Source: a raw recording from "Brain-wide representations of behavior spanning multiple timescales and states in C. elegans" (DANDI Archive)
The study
The authors record neurons across the head of freely crawling adult C. elegans while measuring locomotion and feeding with a separate camera, to ask how neurons represent behaviour, over which timescales, and how this depends on the animal's state.

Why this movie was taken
It is one of many similar recordings, not chosen for what it shows, from an animal given one brief heat pulse about halfway through some 16 min. Young adult, NeuroPAL strain SWF702. Nuclei carry a green calcium indicator (GCaMP, brighter when calcium rises) and calcium-insensitive red proteins. Left: GCaMP as recorded, turning with the head. Top right: GCaMP centred and rotated to hold the head roughly still. Bottom right: red markers aligned alike; changes shared with this panel are motion or focus. The excerpt is volumes 775-874 of 1615, about 0.6 s apart, 0 to 59.56 s. An infrared laser warms the animal by about 10 C for 1 s at about 16 s; the warming is gone within 3 s. Recorder's notes mention a few time points lost near volume 850 (about 45 s, if counted in volumes). Lightly smoothed maximum projection over depth, so depth is lost; fast movement smears nuclei; bleaching uncorrected; contrast fixed. Pixels 0.36 µm. Neurons are not identified; the picture may be rotated or mirrored.

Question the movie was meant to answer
Does GCaMP signal in head nuclei change over time, with movement or around the heat pulse, beyond changes shared with the red channel?

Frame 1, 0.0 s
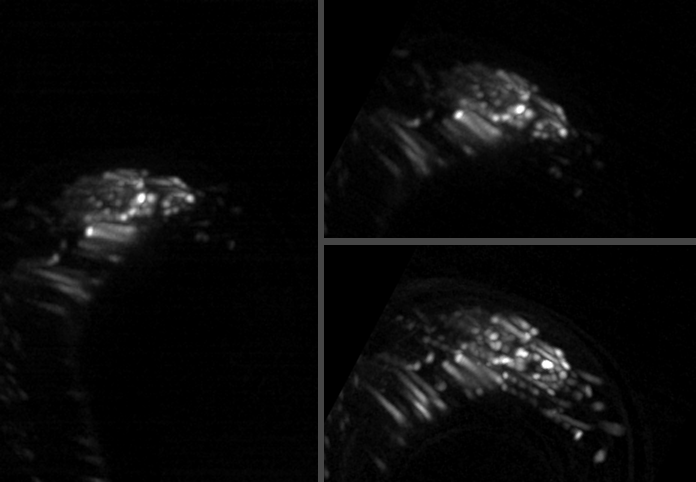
This is the head nervous system of a crawling adult worm. Nuclei are packed into ganglia around the nerve ring, the neuropil where sensory neurons, interneurons and head motor neurons exchange signals. Most C. elegans neurons carry graded calcium signals, with voltage-gated channels letting calcium in as they depolarise; nuclear GCaMP follows this with some delay. Circuits for forward crawling, reversing and turning normally alternate, while head motor neurons drive side-to-side bending. The heat pulse, due at about 16 s, should probe how a brief aversive warming reshapes this activity. In other work, noxious heat excites thermosensory neurons such as AFD and FLP and triggers reversal and turning.

Here, before the pulse, the animal is strongly bent, with its neck curving away from the ganglia and a sparser group of nuclei reaching toward what is probably the nose. Neck nuclei are drawn into parallel streaks in both channels, so that part of the body is moving while the volume is scanned. GCaMP is uneven: a few nuclei in the ganglia outshine their neighbours, and the brightest differ from the brightest red nuclei, whereas the nuclei toward the nose are clear in red but faint in GCaMP. That could reflect calcium or simply expression level; only change over time will separate them.

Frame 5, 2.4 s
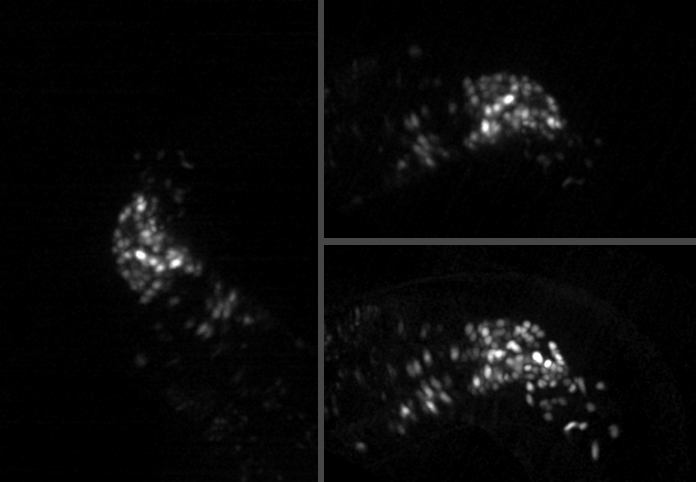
The worm backs along a curved track, with its command interneurons set for reversal: the separate locomotion camera recorded backward crawling over this whole interval, at about 0.04 mm/s. Its neck keeps its curve to the same side while head and neck swing together through a quarter turn, at a steady 35 to 40 degrees per second. Because the neck turns with the head and the bend does not flip, this is the body drawing the head back along its own curve rather than a nose sweep. The streaked nuclei have resolved into discrete spots by 0.6 s, so whatever smeared the neck at the start was brief.

The same two GCaMP-bright nuclei, one within the ganglia and one at their edge toward the neck, stay conspicuous throughout, which fits sustained calcium or high expression. By 2.4 s the dark gap between the anterior nuclei and the main ganglia, probably the nerve ring, has closed in both channels, so bending or rolling explains it. No GCaMP change clearly exceeds this shared motion.

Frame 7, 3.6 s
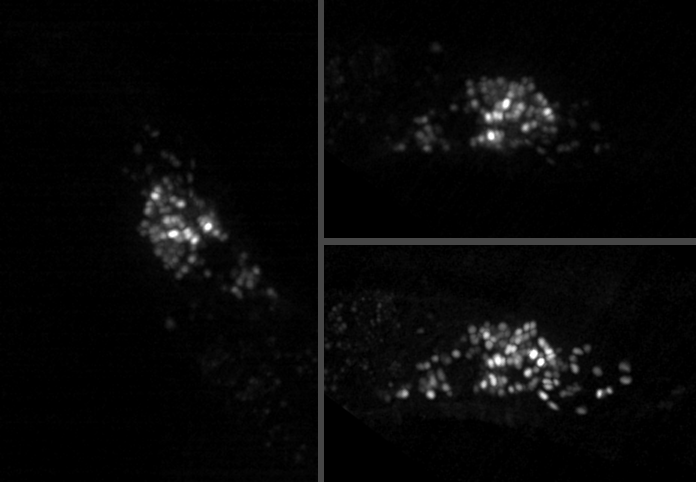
The worm is unbending its head, in just over a second, as its reversal comes to an end; the locomotion camera puts that end at 3.6 s. The nuclei toward the nose, which hooked toward the inside of the curve at 2.4 s, lie almost in line with the neck by 3.6 s, with 3.0 s in between. Body-wall muscle on the inner side is probably relaxing while the opposite side contracts, as head motor neurons such as SMD and RMD alternate their drive; muscle is not visible here. As the bend opens, a cluster on the formerly inner side separates from the main ganglia in both channels, so it reflects tissue unfolding rather than activity.

Neck nuclei, streaked at 2.4 s, are discrete from 3.0 s, so neck motion has slowed as the backing stops. The same GCaMP-bright nuclei persist through this change in posture, so their brightness does not obviously follow head bending.

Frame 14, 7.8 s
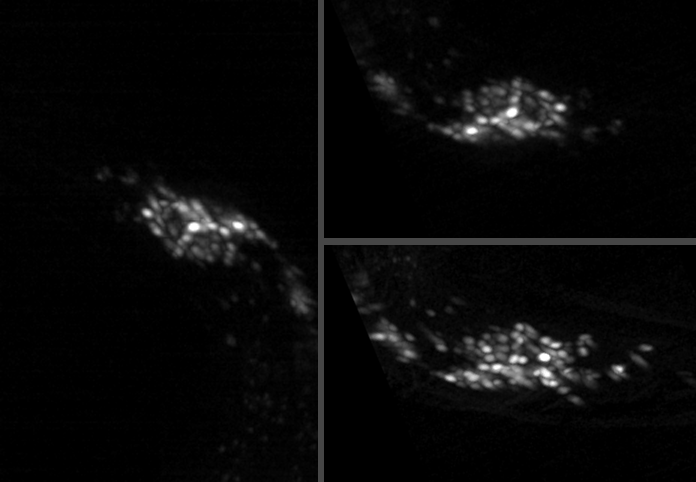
The worm soon starts backing again, recorded from 4.8 s, and carries its straightening on into a new neck bend, apparently to the side opposite the earlier one. A quick movement along the body axis at 4.2 s smears the neck nuclei in both channels; the head then turns further until 6.0 s, nearly pauses to 6.6 s, and swings back by about 25 degrees as the bend deepens to 7.8 s. The cluster on the formerly inner side now lies along the outer edge, where a thin chain of nuclei links it to the neck cluster. That chain is probably the ventral ganglion running back to the retrovesicular ganglion, making this a dorsal bend. Because the animal is backing, the bend probably reaches the neck from the body, driven by the reversal circuit and ventral-cord motor neurons, rather than starting as a head swing.

The two GCaMP-bright nuclei stay bright through both bends, so neither looks locked to bend direction. Nuclei stretched at 7.8 s are stretched in red too, so this is motion, not calcium. The heat pulse is still to come.

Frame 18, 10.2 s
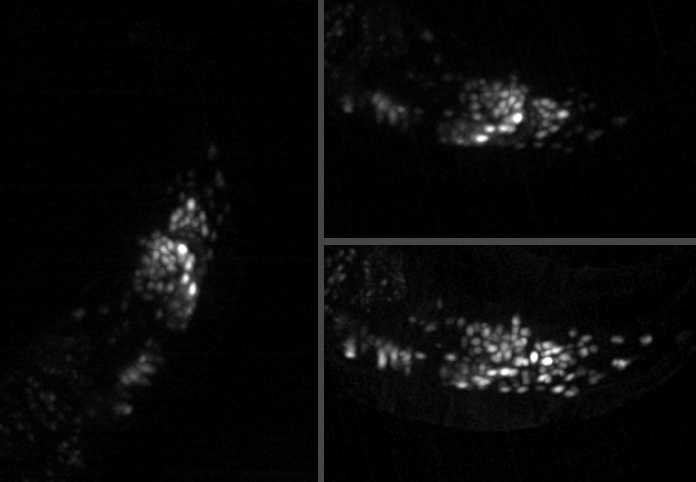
The worm is backing along its curved track, with the reversal circuit engaged, while its neck bend opens and head and neck swing together through roughly 80 degrees, fastest between 7.8 and 9.0 s. Backward crawling is recorded throughout, at about 0.02 to 0.03 mm/s. The curve becomes shallower but keeps its side, and the head rotates away from the inside of the curve, coming to point much as the neck did earlier; crawling forward into this bend should turn the head the other way. Crosswise smearing of neck nuclei in both channels shows continued sideways motion.

As the head unfolds, the ventral chain shortens and a dark band, probably the nerve ring, reopens behind the anterior ganglion. The two GCaMP-bright nuclei persist. Nuclei between them stand out more by 10.2 s, but red nuclei there are bright too, so overlap or focus probably explains much of it. No clear independent calcium change appears before the pulse, still about 6 s away.

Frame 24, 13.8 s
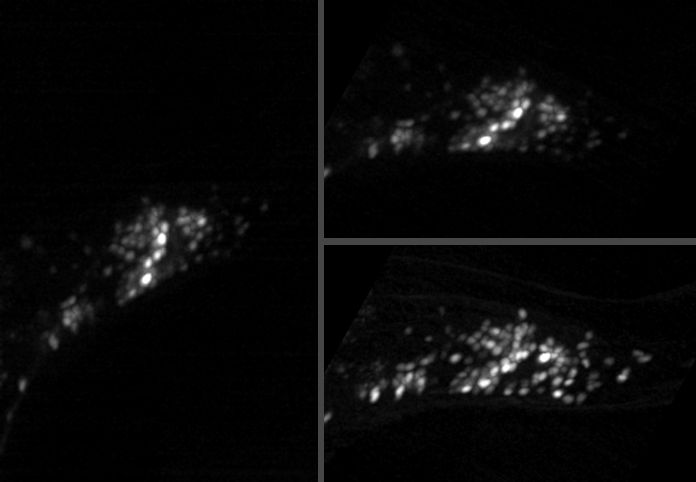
The worm, still backing at about 0.03 mm/s, swings its head out of the dorsal bend and into a shallow bend on the opposite, probably ventral, side. Most of the roughly 45-degree turn is over by 12.0 s, and the posture then changes slowly. Motor drive at the neck has probably shifted from dorsal to ventral muscle as the backward wave brings the next bend forward. The inner edge of the new curve carries the chain of nuclei and, from about 11.4 s, a faint line with isolated nuclei trailing behind the neck cluster. This fits the ventral nerve cord with its motor neurons, and so strengthens the earlier ventral assignment.

The two GCaMP-bright nuclei persist through a third posture. Both have been bright for most of a long reversal, so sustained reversal-related calcium is possible, as is high expression. Those between them line up as a bright row by 13.8 s, but the red nuclei form a similar row, so rotation or overlap explains this best. No independent calcium change stands out just before the pulse.

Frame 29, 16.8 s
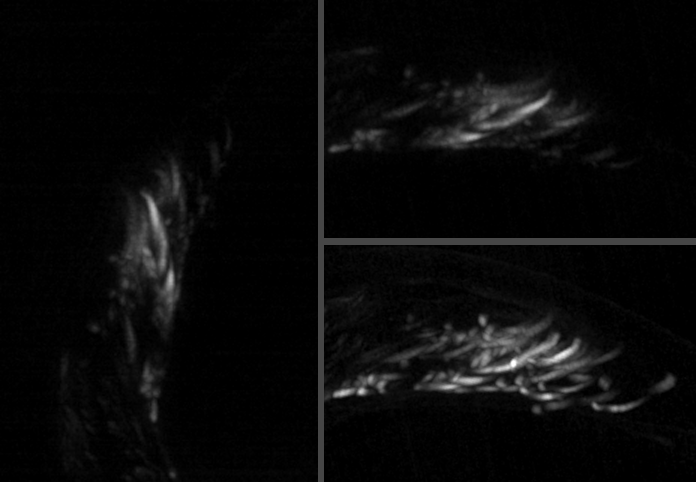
The heat pulse reaches a worm that is already backing, and it lurches abruptly, making its fastest head movement so far. Until 15.6 s its ventral bend deepens gradually, with the ventral cord along the inner edge. At 16.2 s nuclei near the nose and in the body smear, and by 16.8 s most head nuclei are long streaks in both channels, mainly along the body axis, while the head swings about 45 degrees nearly into line with the neck. A reaction to the heat is likely, since other heated worms also lurch at this moment, but the reversal was recorded from 4.8 s, so heat did not start it. Mean backward speed, about 0.02 mm/s, does not rise, so a sustained escape is not shown. In other work AFD and FLP sense noxious heat at the head [PMC3308950].

GCaMP drops across the ganglia: relative to red it falls by about a fifth at 16.2 and 16.8 s, while red dims only partly. Other heated worms show the same drop. Its breadth and timing fit warming dimming GCaMP itself more than every neuron losing calcium. Smearing hides single cells at 16.8 s.

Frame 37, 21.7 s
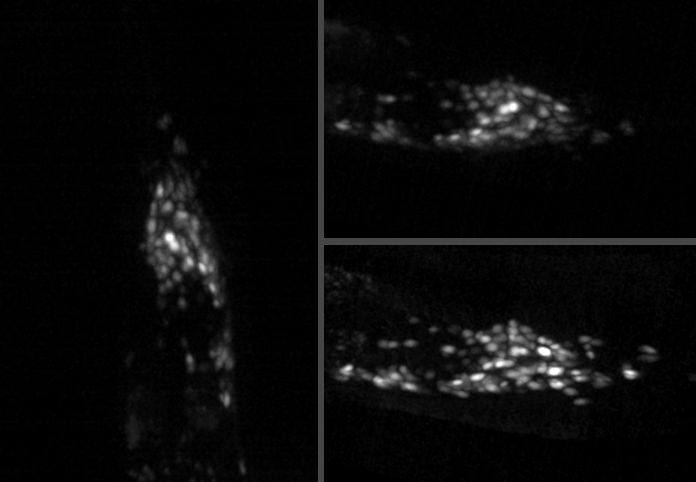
The worm's lurch ends within about a second, its reversal stops at 19.3 s, and it passes through a near standstill toward forward crawling. Head nuclei are discrete again at 17.4 s. The neck's ventral bend deepens by 18.7 s, with the ventral cord along its inner edge, and barely changes between 19.3 and 19.9 s, matching a recorded mean velocity near zero. The neck then straightens by 21.1 s and begins a slight dorsal bend by 21.7 s, as command drive probably passes from the reversal to the forward circuit and motor drive from ventral to dorsal muscle.

GCaMP across the ganglia recovers in step with cooling, back to its pre-pulse level relative to red by about 19 s. The edge nucleus of the anterior ganglion that grows more visible from 19.3 s only regains its earlier brightness. One nucleus does more: just beside the brightest nucleus, on its neck side, a GCaMP spot emerges by about 18 s, is conspicuous by 18.7 s and stays so, with hardly any red. None as bright stood there earlier. It is the best candidate for a heat-evoked calcium rise, although the switch of state or a roll out from behind its bright neighbour could also reveal it. No ganglion-wide rise accompanies it.

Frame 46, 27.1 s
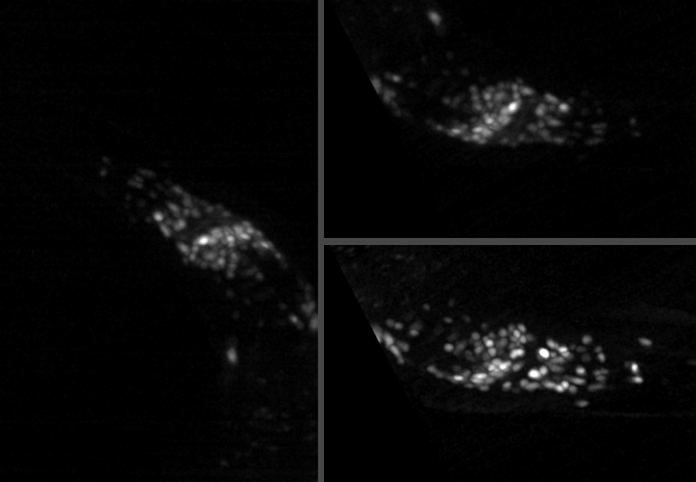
A cell on the dorsal side of the neck fires a clear calcium transient. Its GCaMP is faint but present from the start, then jumps at 24.1 s and by 24.7 s reaches about seven times its pre-pulse level, while red there stays near background. It moves with the bending neck and stays bright to 27.1 s. An earlier dorsal bend left it faint, so posture or focus is an unlikely cause. Onset falls about 8 s after the pulse and 1.2 s before the next recorded reversal; a similar neck cell flashes about 6 s after heat in one other worm, but not visibly in two more, so a heat link is open.

The worm first crawls forward, at about 0.06 mm/s, swinging head and neck dorsally by roughly 50 degrees, mostly before 23.5 s; it backs again from 25.3 s, and a dorsal neck bend develops by 27.1 s. During the forward bout a nucleus on the dorsal edge of the ganglia doubles in GCaMP from 22.3 s with red steady, and fades again by 27.1 s. The neck-side ventral-ganglion nucleus does the reverse, losing about 40 percent by 25.3 s with little change in red. The spot that appeared beside the brightest nucleus fades by about 26.5 s. Single neurons thus change calcium in opposite directions, without a shared surge.

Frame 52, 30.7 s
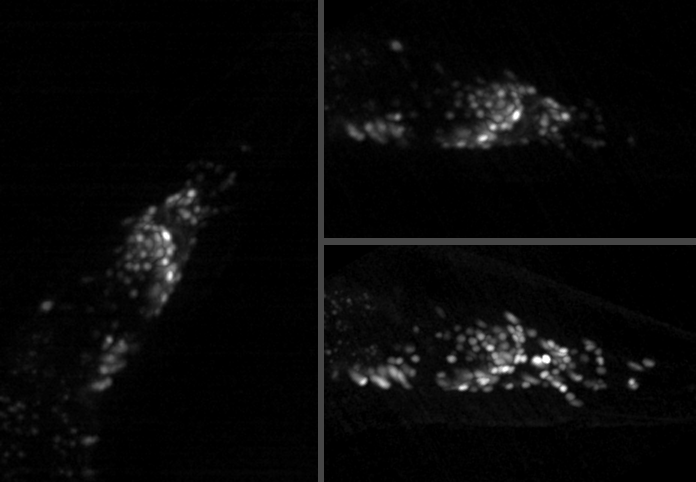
The worm is backing, as recorded from 25.3 to 30.7 s, and in doing so unrolls its dorsal bend and swings its head about 90 degrees toward the ventral side. Most of the turn is over by 28.9 s; neck nuclei smear crosswise in both channels at 27.7 s, and the animal is nearly straight by 30.7 s. The head takes up the direction the body behind it had at the start, as it should when the reversal circuit draws it back along its track.

The dorsal neck cell holds its GCaMP to about 28.3 s, then loses it smoothly, to about half by 30.7 s, with red unchanged. Calcium is therefore probably decaying after the transient. Scattered specks farther back, probably gut granules, show in red too, which makes gut a less likely source.

The neck-side ventral-ganglion nucleus, dim at the start of this reversal, recovers steadily: its GCaMP climbs by about half from 27.7 to 30.7 s while its red counterpart stays about as bright. It trails the start of backing by some 2 to 3 s, as a slow nuclear reporter of a reversal-related neuron might, although rotation could add to the rise.

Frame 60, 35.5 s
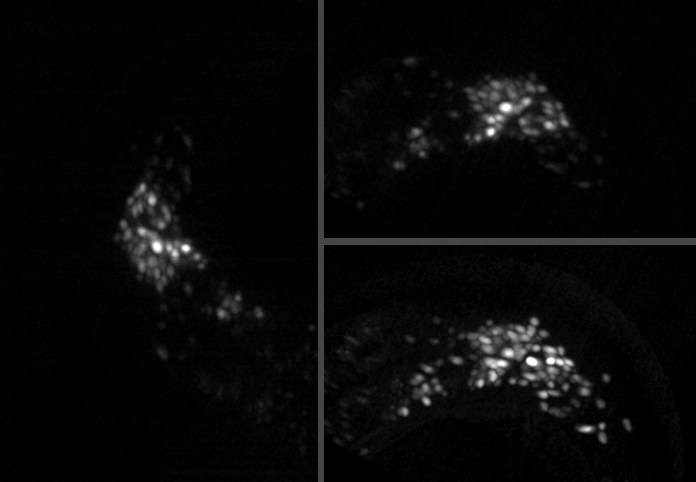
The worm backs along a ventral curve, recorded from 31.3 to 35.5 s after only a brief break, with the reversal circuit driving its bending wave from body toward head. At 32.5 s the sharpest bend lies in the body behind the neck; it then passes through the neck and by 34.9 s reaches the ganglia. The head takes up the direction the neck held at 32.5 s, while the neck takes up the body's. In forward crawling this wave should run the other way.

The neck-side ventral-ganglion nucleus continues to brighten until about 31.9 s and then holds near its pre-pulse level, with red no brighter than before. It has now dimmed in a forward bout and recovered through backing, as a sustained reversal-related calcium signal would. The dorsal neck cell fades almost to its resting brightness by 35.5 s, continuing the smooth decay that began while the neck was still bent dorsally, so falling calcium explains it better than focus. Between 34.9 and 35.5 s the ganglia rearrange in both channels, so rolling and overlap probably explain the enlarged bright nucleus.

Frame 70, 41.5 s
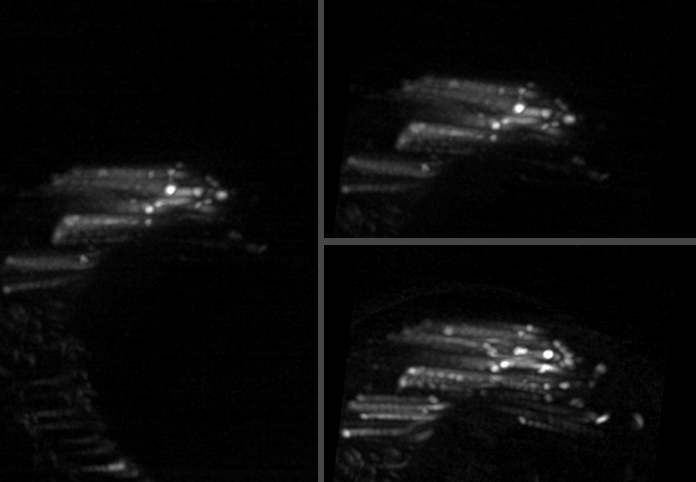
The worm has stopped backing and, after a pause, begins creeping forward into a ventral turn, as command drive probably passes from the reversal circuit to forward neurons such as AVB. Until 37.3 s its posture hardly changes, and recorded velocity stays near zero to about 39 s, then averages only 0.02 mm/s. By 39.7 s the head turns toward the inside of the ventral bend, and by 40.3 s the neck has taken up roughly the head's former direction, so the bend now travels from head to body.

By 41.5 s the head has swung much further ventrally. Head, neck and body nuclei all smear in the same direction in both channels, even where this crosses the body axis, so a whole-body shift or tracking correction is likelier than a propulsive wave.

The bright ventral-ganglion nucleus stays bright through 40.9 s, past the recorded end of backing. Since the animal is mostly paused or very slow, this fits a reversal-related signal that lingers until forward crawling is established, but it does not prove one. The dorsal neck cell stays at its resting brightness. At 41.5 s calcium is unreadable in most nuclei.

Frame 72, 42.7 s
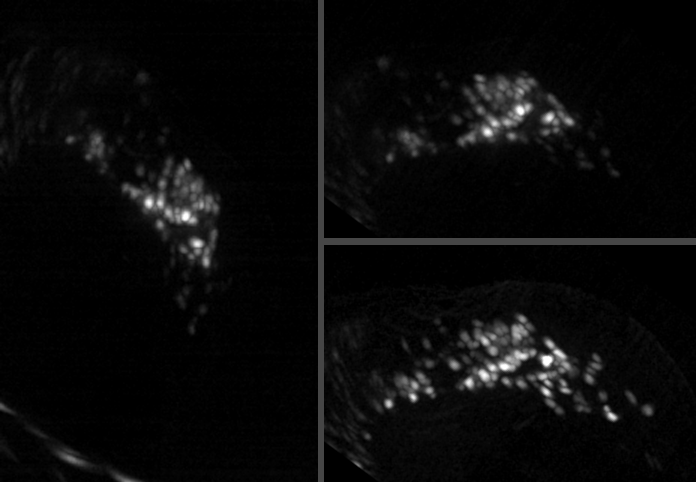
The worm curls into a deep ventral turn, probably an omega turn, in which strong ventral muscle contraction brings the head round toward the body and reorients the animal; it moves forward as it does so, at a recorded 0.04 mm/s. By 42.1 s the head, neck and body form an open C with the ventral cord along its inner side. By 42.7 s the head has swung about 30 degrees further inward, facing a stretch of its own body across the gap. The neck takes up roughly the head's former direction, as forward propulsion into the turn requires. In other work, SMD and RIV neurons help drive such ventral turns after reversals, which fits the backing that ended about 6 s earlier.

The nerve-ring gap opens behind the anterior ganglion in both channels, so tissue bending explains it. One anterior-ganglion nucleus becomes conspicuous in GCaMP at 42.7 s, while its apparent red counterpart was already bright at 42.1 s. That could be calcium rising with the turn, but one volume cannot exclude overlap or focus. The ventral-ganglion nucleus is still bright.

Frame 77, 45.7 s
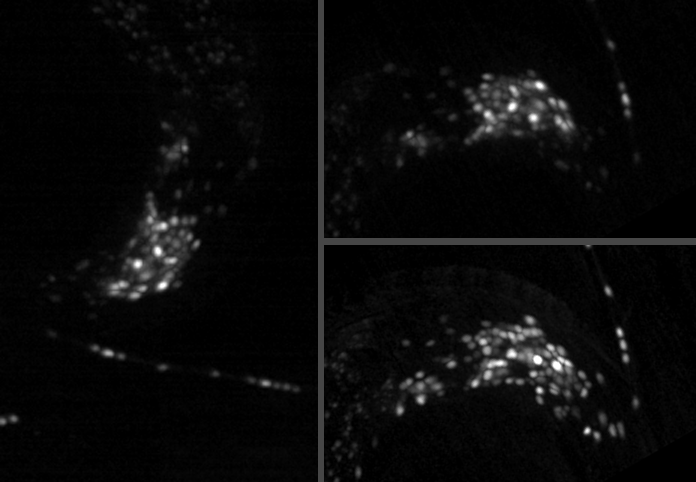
The worm tightens its omega turn: its head sweeps roughly 70 degrees further ventrally, and its nose comes close to its own body. The stretch facing it resolves into a fine line of separate nuclei in both channels, probably ventral-cord motor neurons, so ventral side faces ventral side as an omega posture requires. The neck takes up the head's former direction by about 44.5 s, then nearly holds while the head keeps curling, so forward propulsion plus strong ventral contraction probably drives the turn. The nerve-ring gap closes by 43.9 s in both channels, a posture effect.

Single nuclei change their calcium in opposite directions. A nucleus on the dorsal edge of the ganglia, probably the one bright in the earlier forward bout, more than doubles in GCaMP by 45.7 s while red stays weak. A weakly red nucleus deeper on the neck side also stands out from 43.9 s. The neck-side ventral-ganglion nucleus instead dims steadily, by about 40 percent since 42.7 s, with little change in red, as it did in that forward bout. These shifts fit forward-related and reversal-related neurons, although rolling contributes. The anterior-ganglion nucleus stays bright, but a bright red neighbour leaves expression or overlap possible.

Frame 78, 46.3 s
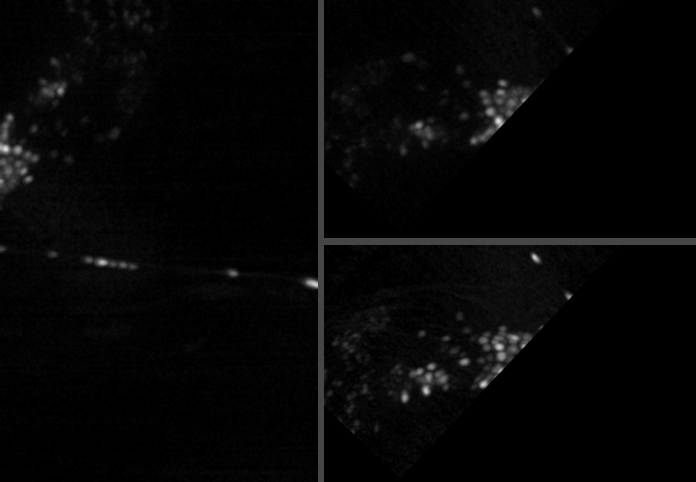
The worm is still tightening its omega turn. Relative to the ganglia, the stretch of ventral cord facing them comes about a quarter closer while sliding little along its length. The neck swings nearly 30 degrees toward the head's former direction, and the visible part of the ganglia tilts further ventrally. Ventral muscle is probably still contracting as forward propulsion feeds the neck into the turn.

Head, neck and facing body also jump together by a much larger distance, with nuclei still discrete. A tracking error or stage correction is therefore likelier than muscle action, and this is probably where the recorder noted lost time points.

The anterior ganglion and much of the main ganglia leave the field in both channels. The anterior nucleus and the dorsal-edge nucleus cannot be followed, so their disappearance is not falling calcium. The one bright GCaMP nucleus left near the field's edge has little red, so it is probably the weakly red nucleus that brightened during the turn rather than the neck-side ventral-ganglion nucleus, which had dimmed. It is too close to the edge to judge further.

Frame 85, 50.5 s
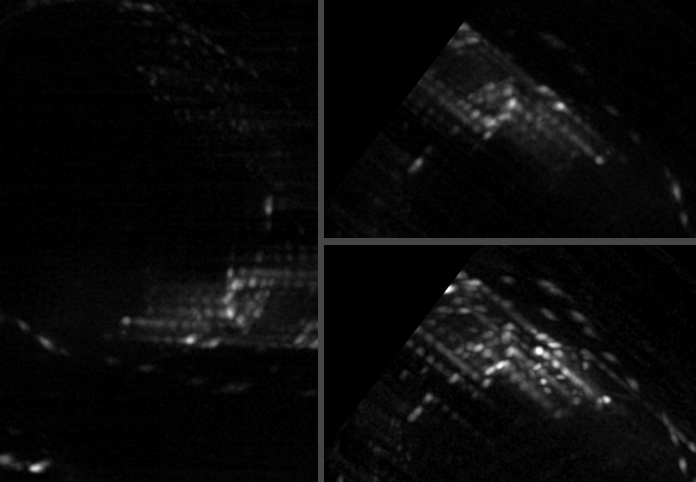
The worm probably remains coiled in its omega turn while the microscope loses and recovers its head, and it makes little net progress, with recorded mean velocity near zero. The main ganglia have mostly left the field by 46.9 s. At 47.5 and 48.1 s head nuclei repeat along straight tracks, turning through a right angle at 48.1 s; such stepped copies in both channels indicate stage correction during scanning, not muscle action.

At 48.7 and 49.3 s the field shows instead a compact cluster, which at 49.3 s is seen joined to a chain of nuclei, probably tail ganglia at the end of the ventral cord. This would fit a turn that brings head and tail together, but the cluster's identity is a guess. One nucleus there outshines its red counterpart in GCaMP, which could be calcium or expression.

By 50.5 s the head is back while an arc of body curves around it, and the locomotion camera records the start of a new reversal, as the reversal circuit takes over from the turn. Motion copies overlap the ganglia, so neither the tightness of the coil nor the earlier GCaMP candidates can be judged.

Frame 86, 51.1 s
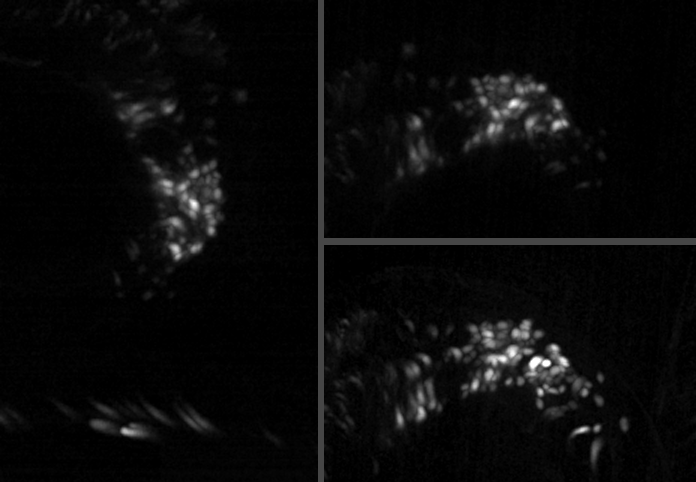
The worm has begun backing out of its omega turn, in a reversal recorded from 50.5 s, and its head is again in view, still bent ventrally. The neck, ganglia and sparse nose nuclei form a moderate arc, with the probable retrovesicular cluster on its inner side. A wide gap separates the nose from the stretch of body it faces, so the coil is probably loosening as the reversal circuit draws the head away.

Most ganglion nuclei are discrete, while neck nuclei smear crosswise and some nose nuclei trace curved streaks in red. The facing stretch smears too, obliquely to its own length. Different body parts therefore seem to move differently, as in active bending, though scan timing could contribute.

GCaMP and red still rank the nuclei differently: the brightest red pair is not brightest in GCaMP. No nucleus on the dorsal edge shines as it did late in the turn, and the nucleus in the position of the neck-side ventral-ganglion one is only moderate. Both fit forward-related calcium having fallen and reversal-related calcium having yet to rise, but the gap in tracking leaves their matching uncertain.

